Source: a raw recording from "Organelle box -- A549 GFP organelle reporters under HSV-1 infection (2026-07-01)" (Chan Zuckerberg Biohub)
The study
Live A549 human lung adenocarcinoma cells, each well carrying one GFP-tagged organelle marker, are left uninfected or infected with mCherry-tagged herpes simplex virus 1 (HSV-1) at MOI 3 and imaged on a spinning-disk confocal.

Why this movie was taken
It is one of 16 infected fields (well B2) filmed with this marker; 9 uninfected fields (well A2) serve as control. The collection records organelle markers with and without virus; this field was not chosen for what it shows. Four panels of one field: top left, GFP-tagged H2BC21 (chromatin marker), a maximum projection that may not span the cells' whole depth; top right, label-free phase, one plane; bottom left, the virus's mCherry, which fills infected cells, one plane; bottom right, Hoechst (DNA), one plane. Seven frames at 0, 3, 6, 9, 12, 15 and 18 h after virus was added; 0.351 µm per pixel. Cells can move, divide or detach unseen between frames. Fluorescence is shown at fixed contrast with gamma 0.7, and the brightest parts can saturate. Bleaching, drift and focus are uncorrected. Fields of one well may overlap and are not independent replicates.

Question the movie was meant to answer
None is stated; it can be used to ask whether, when and how chromatin, DNA stain, cell shape and viral mCherry signal change after virus is added.

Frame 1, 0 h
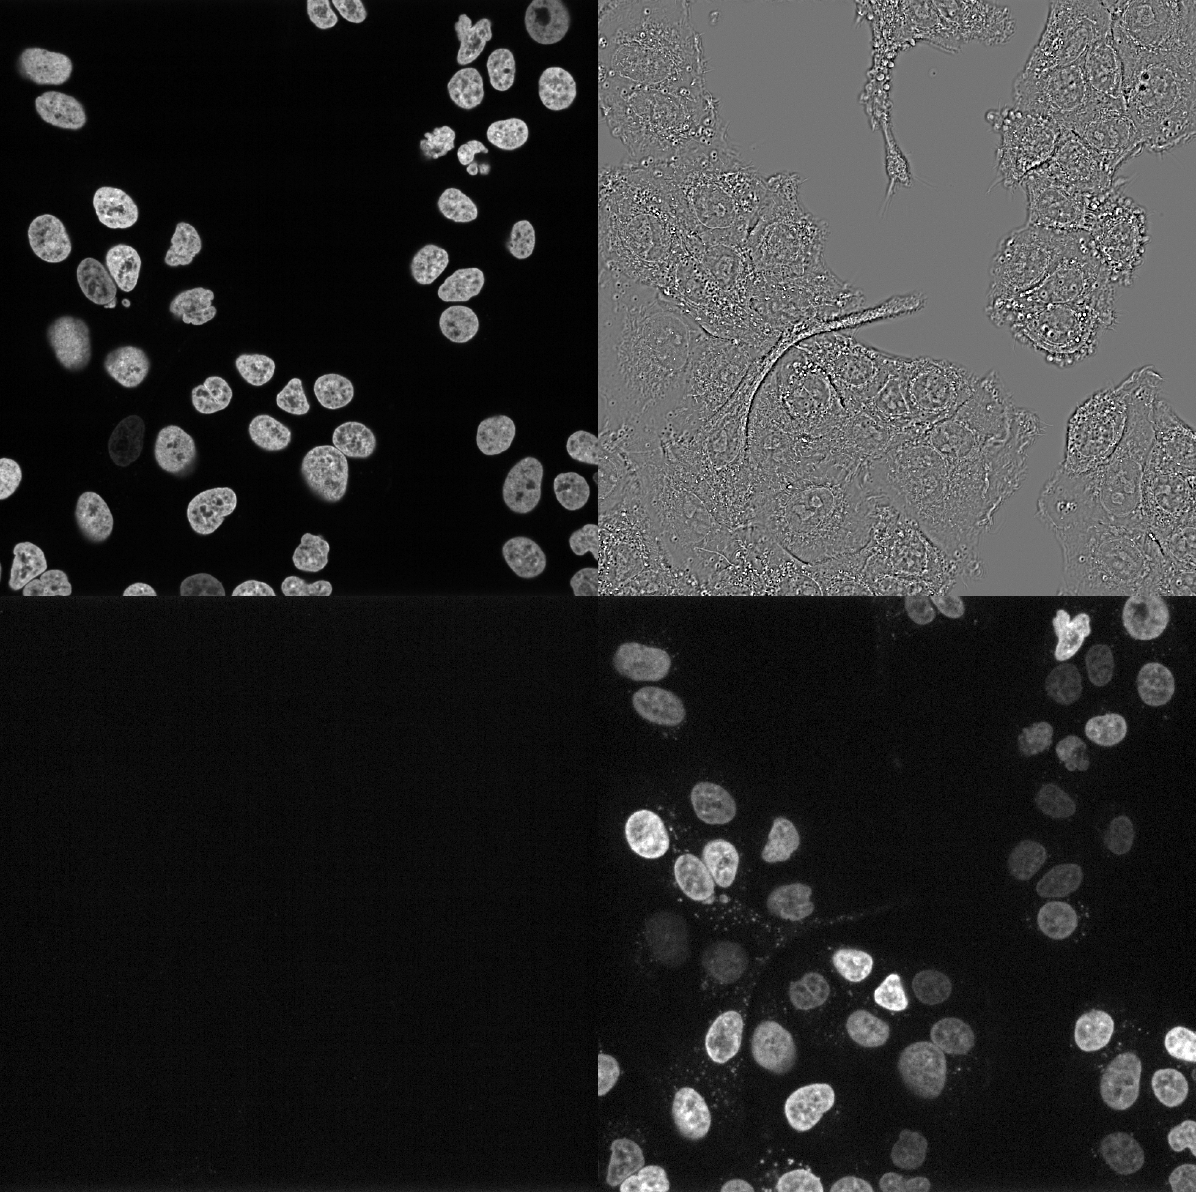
These A549 lung carcinoma cells still keep their nuclei in the uninfected arrangement, at the moment HSV-1 is added. H2BC21-GFP is a core histone built into nucleosomes, so it maps host chromatin: it fills most nuclei to the edge with a fine mesh of denser and looser regions, broken by dark holes that are probably nucleoli. Hoechst, which binds DNA directly, marks the same nuclei, but its brightness varies widely from cell to cell, probably from differences in dye uptake, DNA content and nuclear height in the single plane.

Most cells lie flat in cohesive islands with bare substrate between them, and one long, thin cell or process stretches across an island. A few cells at the margin of the right-hand island already carry blebs, and a few nuclei are lobed or fragmented, with small satellite bodies. Stressed edges and abnormal nuclei therefore exist before any viral effect and cannot later be blamed on infection by shape alone.

No cell shows viral mCherry, as expected, since the virus must first enter, deliver its genome through a nuclear pore and express its genes. In other work, HSV-1 then builds replication compartments inside the nucleus that push host chromatin toward the rim [PMC6832731]. The experiment can test whether that happens here, and whether it tracks with mCherry and cell rounding. At MOI 3, most but probably not all cells should receive virus.

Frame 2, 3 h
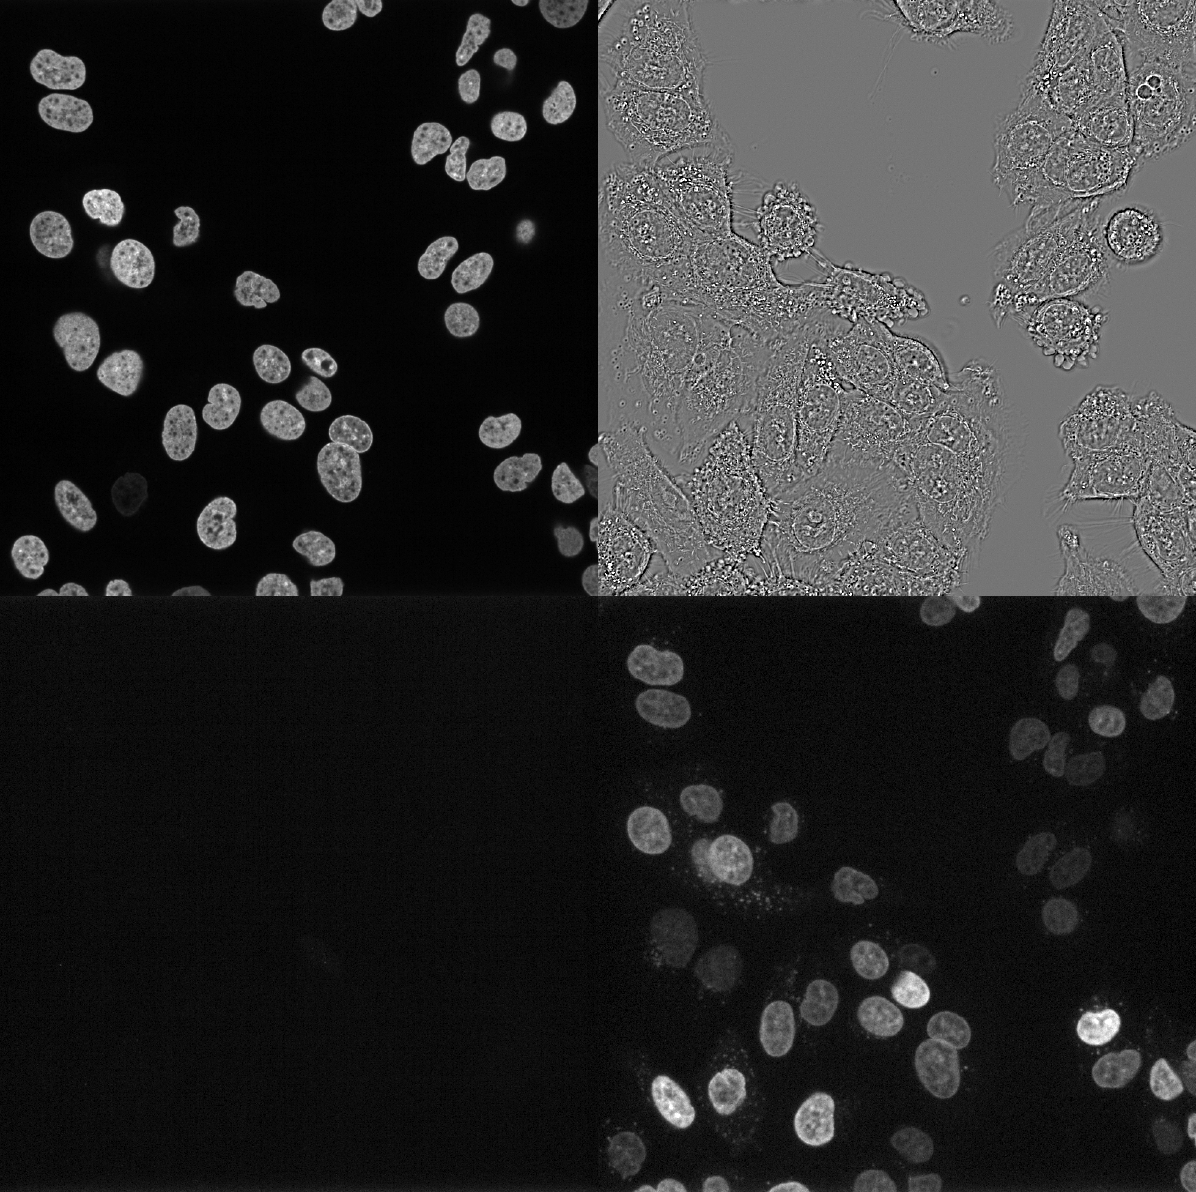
Host chromatin is being reorganised in many cells, before nearly any of them shows viral mCherry. The large irregular gaps in the H2BC21 mesh have given way to many small, round, histone-poor spots. Across three infected and three uninfected fields of this experiment, the largest gap per nucleus is about half as big at 3 h with virus as without it (about 6 against 13 square micrometres), and small round spots are about twice as dense, although the groups match at 0 h. The change therefore goes with infection rather than focus; a general softening of the mesh occurs without virus too. The spots could be early viral compartments, which in other work start as small foci [PMC6832731], or nucleoli breaking up, which HSV-1 is known to cause [PMC13757682].

One small nucleus in the central island is further along: histone is excluded from large, sharp holes and concentrated in a bright clump and rim. The field's only mCherry, barely above background, lies at this nucleus, so this cell is probably the first to express the virus strongly; its Hoechst is weak.

Several cells at island edges have rounded or drawn in, and the long process is gone. These cells lack detectable mCherry, and two in the right-hand island were already blebbing at 0 h, so stress or ordinary movement may explain some of these shapes.

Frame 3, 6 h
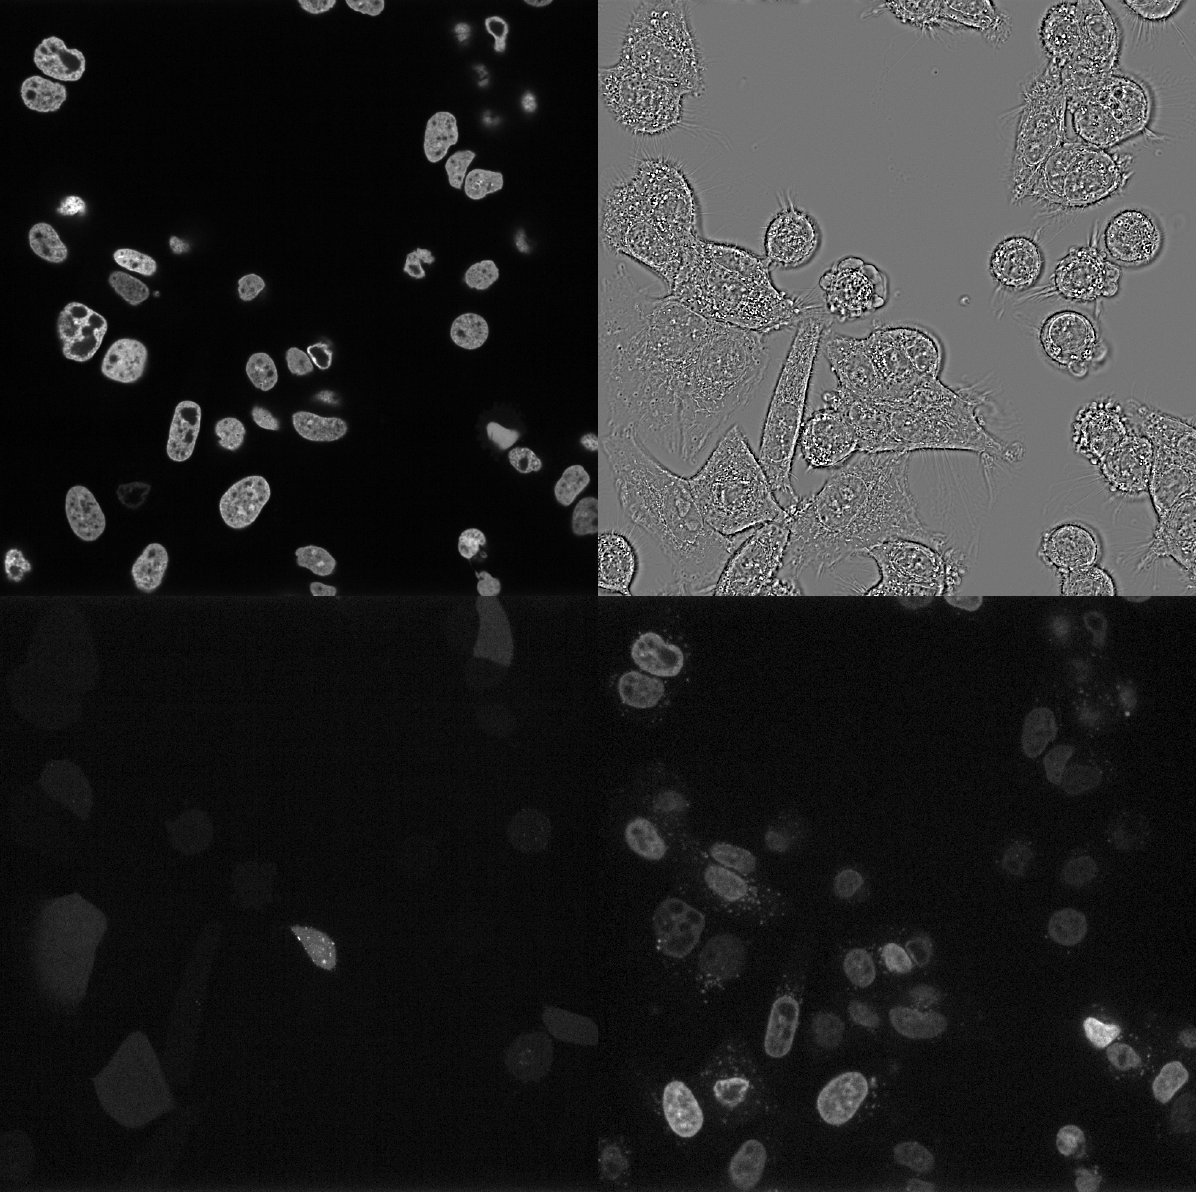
Infection has become visible across the field, and infected nuclei are giving up their interior to histone-free compartments. mCherry is now faint in many cells and brightest in the small central cell flagged at 3 h, whose H2BC21 is reduced to a thin shell around one cavity. Several other mCherry-positive cells show large, sometimes lobed holes with histone pressed into a rim and strands. Hoechst shows matching holes, so host DNA has moved with its histones. These are probably replication compartments that grew or fused from smaller foci; viral DNA inside them would have to stain weakly. Nuclei at different stages suggest unsynchronised infection.

Islands are also breaking up as cells round, bleb and pull away, leaving retraction fibres. Yet one mCherry-positive cell with a heavily hollowed nucleus remains flat, so chromatin displacement does not require rounding. At the right-hand island, one nucleus has instead condensed to a smooth, Hoechst-bright mass with H2BC21 haze around it, probably a dying cell.

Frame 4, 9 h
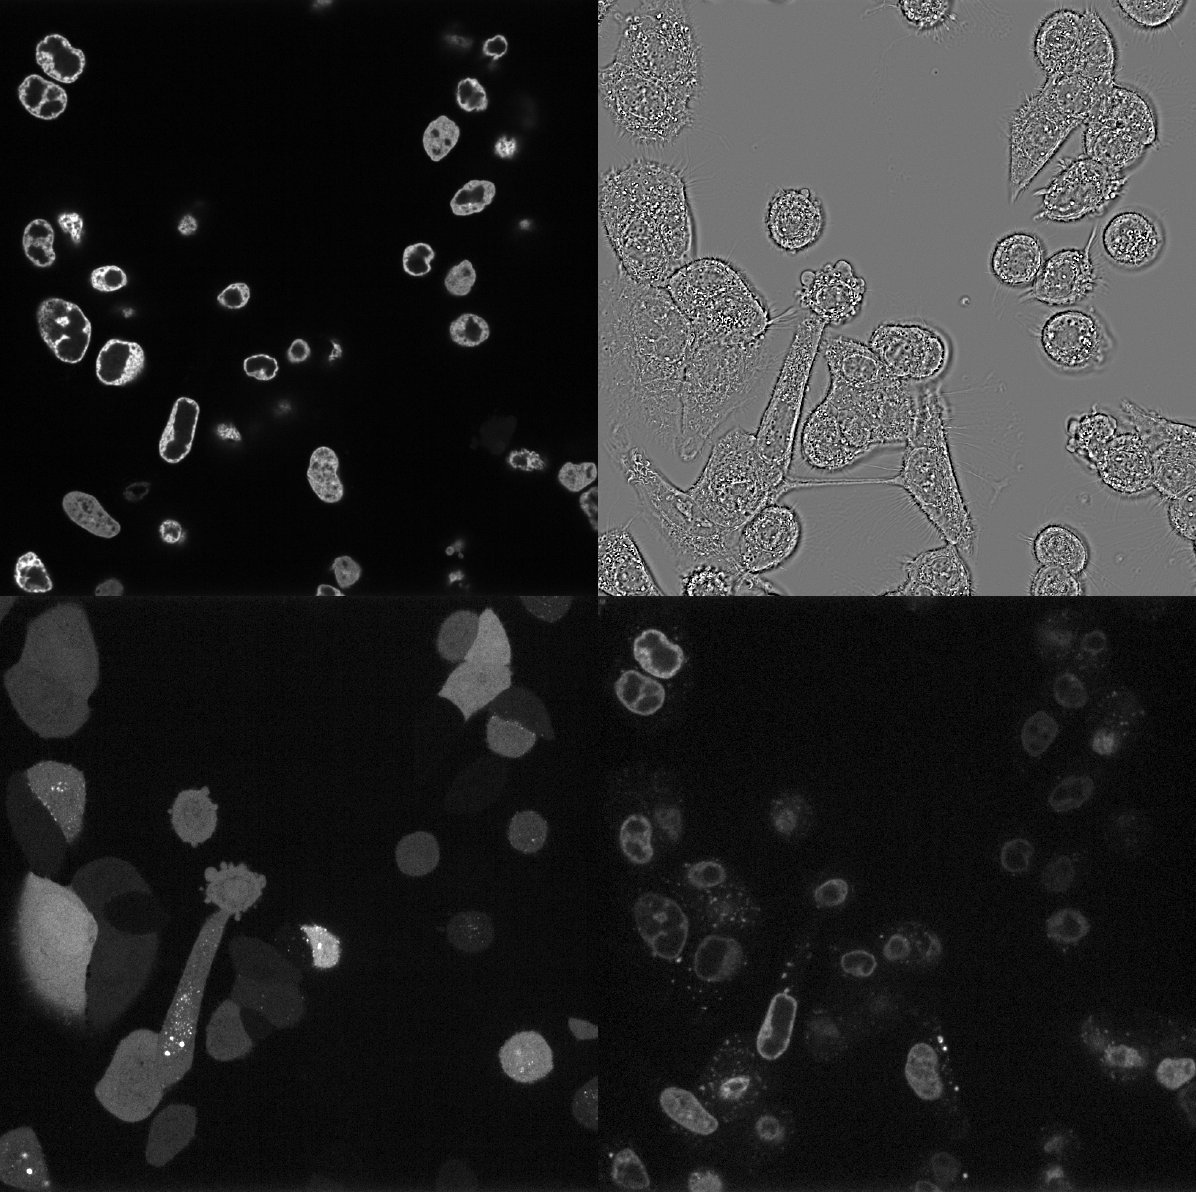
Infection has moved into strong viral gene expression, and compartments now take up most of the interior of many nuclei. mCherry has spread from about a quarter to about three-fifths of the cell-covered area and has risen steeply, though neighbours still differ widely. Several nuclei with partial holes or a mesh at 6 h, including the upper-left pair and the long cell's nucleus, are now ringed by H2BC21, with clumps or strands left inside. Hoechst shows the same rims, fitting replication compartments that merge and press host chromatin to the envelope.

Brighter mCherry broadly goes with a larger histone-free share of the nucleus at this time, as expected if both follow each cell's progress through infection. It is not a strict measure: a dim cell in the left island has a large cavity, with chromatin pushed to one side. A flat cell and a spindle-shaped cell with little or no mCherry keep meshed chromatin, so they are probably uninfected or delayed.

The rounded, blebbing cells near the centre are now clearly mCherry-positive, which strengthens infection as the cause, while the long cell stays extended despite its hollow nucleus. Bright mCherry puncta have appeared in the long cell, and nearly all lie inside its nuclear outline, so there they are more likely viral-protein assemblies or aggregates than cytoplasmic vesicles; some other cells carry puncta outside the nucleus. The condensed nucleus at right has faded while its blebbed body stays in place without detectable mCherry, so it has probably died rather than detached.

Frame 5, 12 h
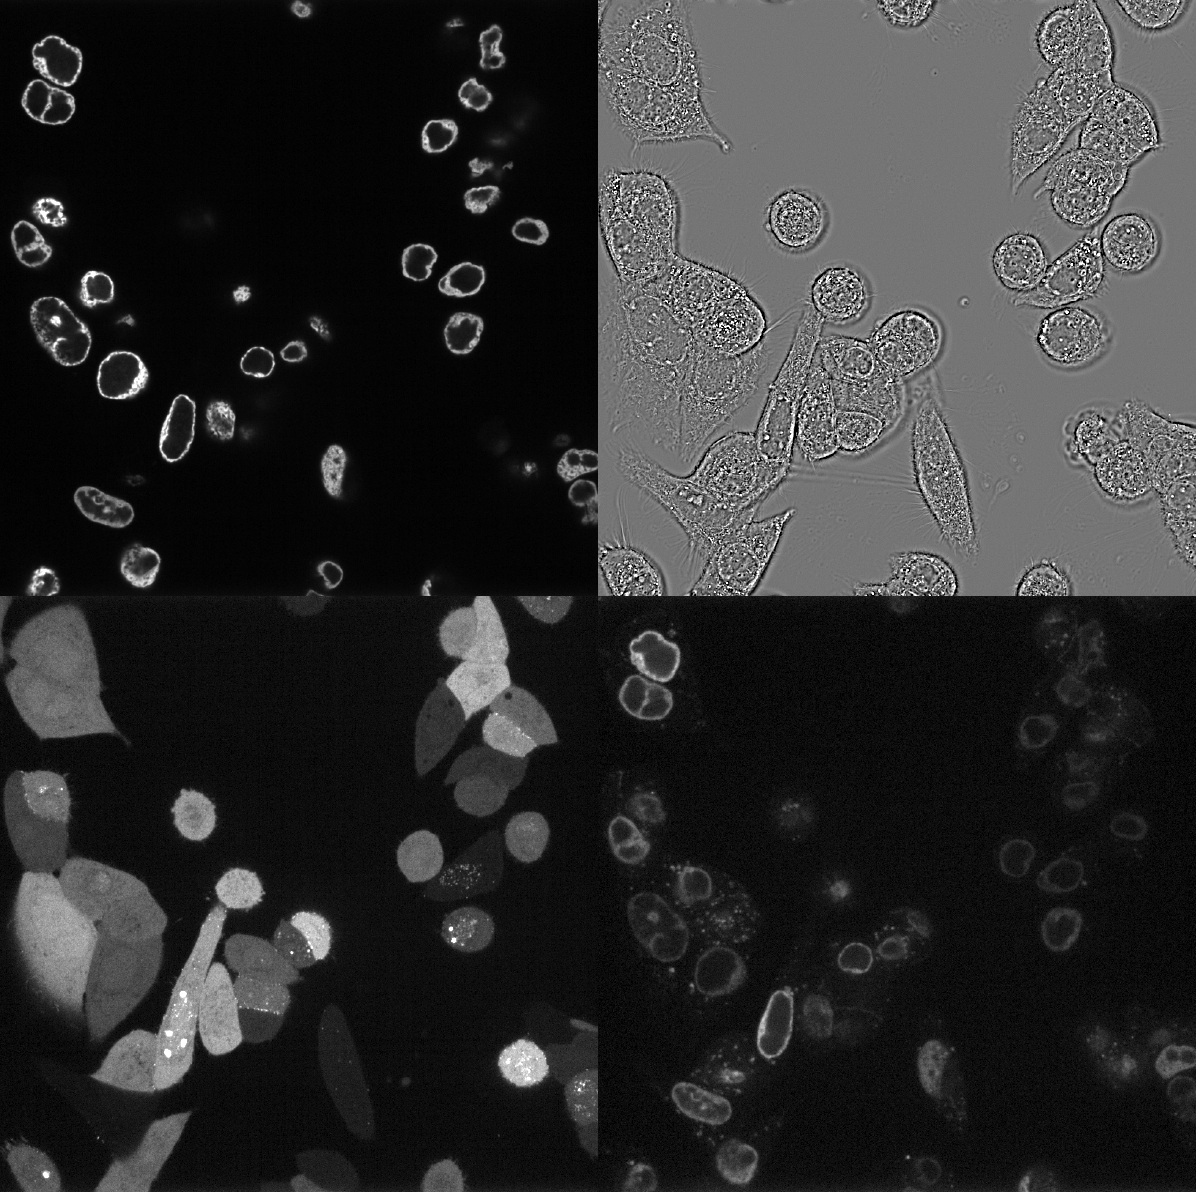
The late-infected cells are catching up, and almost no nucleus in the field keeps its uninfected chromatin arrangement. In the right-hand column, nuclei that were still filled with H2BC21 mesh at 9 h are now hollow rings, and Hoechst shows the same rims. The flat cell at lower left is opening cavities around leftover clumps while its mCherry is still barely detectable, and the spindle cell now shows faint mCherry. Both therefore look delayed rather than uninfected, and chromatin displacement can precede strong reporter signal. In the upper-left pair, one nucleus keeps a clump against its rim and the other has thinned its inner chromatin to a rim and a septum, as expected if compartments press against each other before merging.

mCherry has risen again in most cells. The blebbing central cell has become a smoother sphere and brightened, so its blebbing was not terminal. Nuclear puncta are spreading to more cells: the newly hollowed, kite-shaped cell in the right-hand column, which had none at 9 h, now carries many small ones within its nuclear outline, while the long cell's remain nuclear with no clear change in number. Their place beside displaced chromatin suggests viral-protein assemblies or aggregates in or near the compartments. Other puncta line a cell border in the central cluster, outside any nucleus. Those could be virus or vesicles gathering at contacts, but this marker cannot tell which.

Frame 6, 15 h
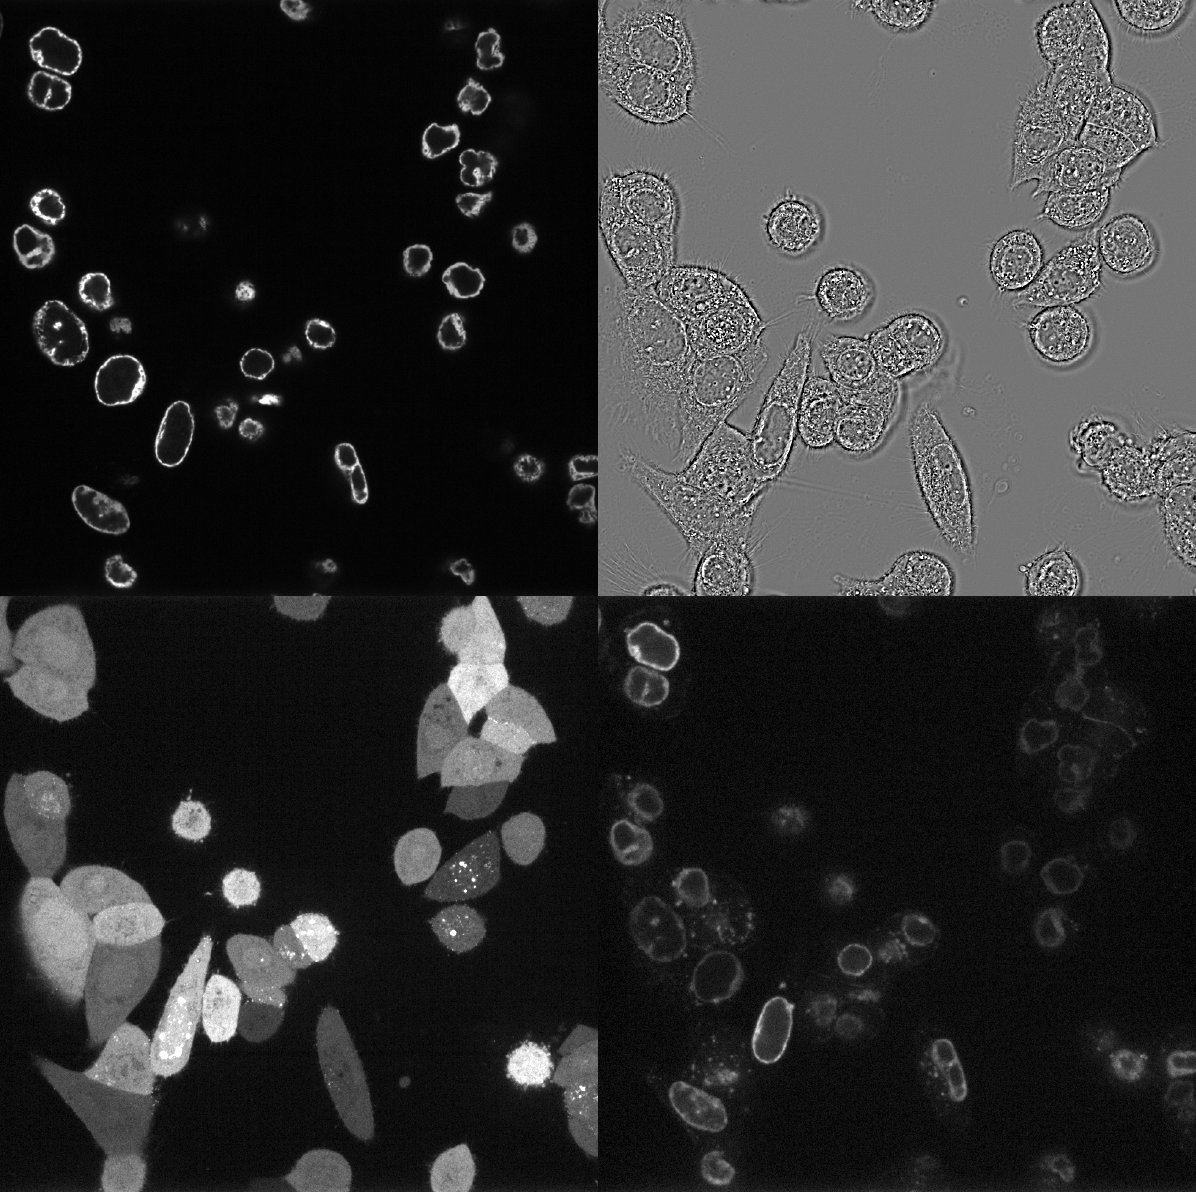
The last holdout has been taken over, so the delay was in timing rather than resistance. The spindle cell's nucleus, still meshed with H2BC21 at 12 h, is now two histone-free cavities divided by a septum; Hoechst shows the same outline, and mCherry has risen from barely detectable to moderate. The whole conversion fits within 3 h, quick for compartments that probably expand as viral DNA accumulates. The flat lower-left cell has also brightened strongly, although some histone clumps remain inside its nucleus.

Most cells hollowed earlier change little in chromatin, suggesting that displacement nears its limit once histone lines the envelope. An exception is the septum in the upper-left pair: it has broken from a complete divider into a strand attached at one end, so its two cavities now probably connect.

Other late changes are mostly outside chromatin: the long cell and upper-left pair have retracted their extended tips, and the isolated round cell has shrunk and brightened, perhaps partly by concentrating its mCherry. In the kite-shaped cell, the nuclear puncta have become fewer-grained and larger, with several along the cavity's edge and a few now in the cytoplasm, as expected if viral-protein assemblies grow or fuse. The long cell's puncta remain nuclear and have brightened without a clear change in number.

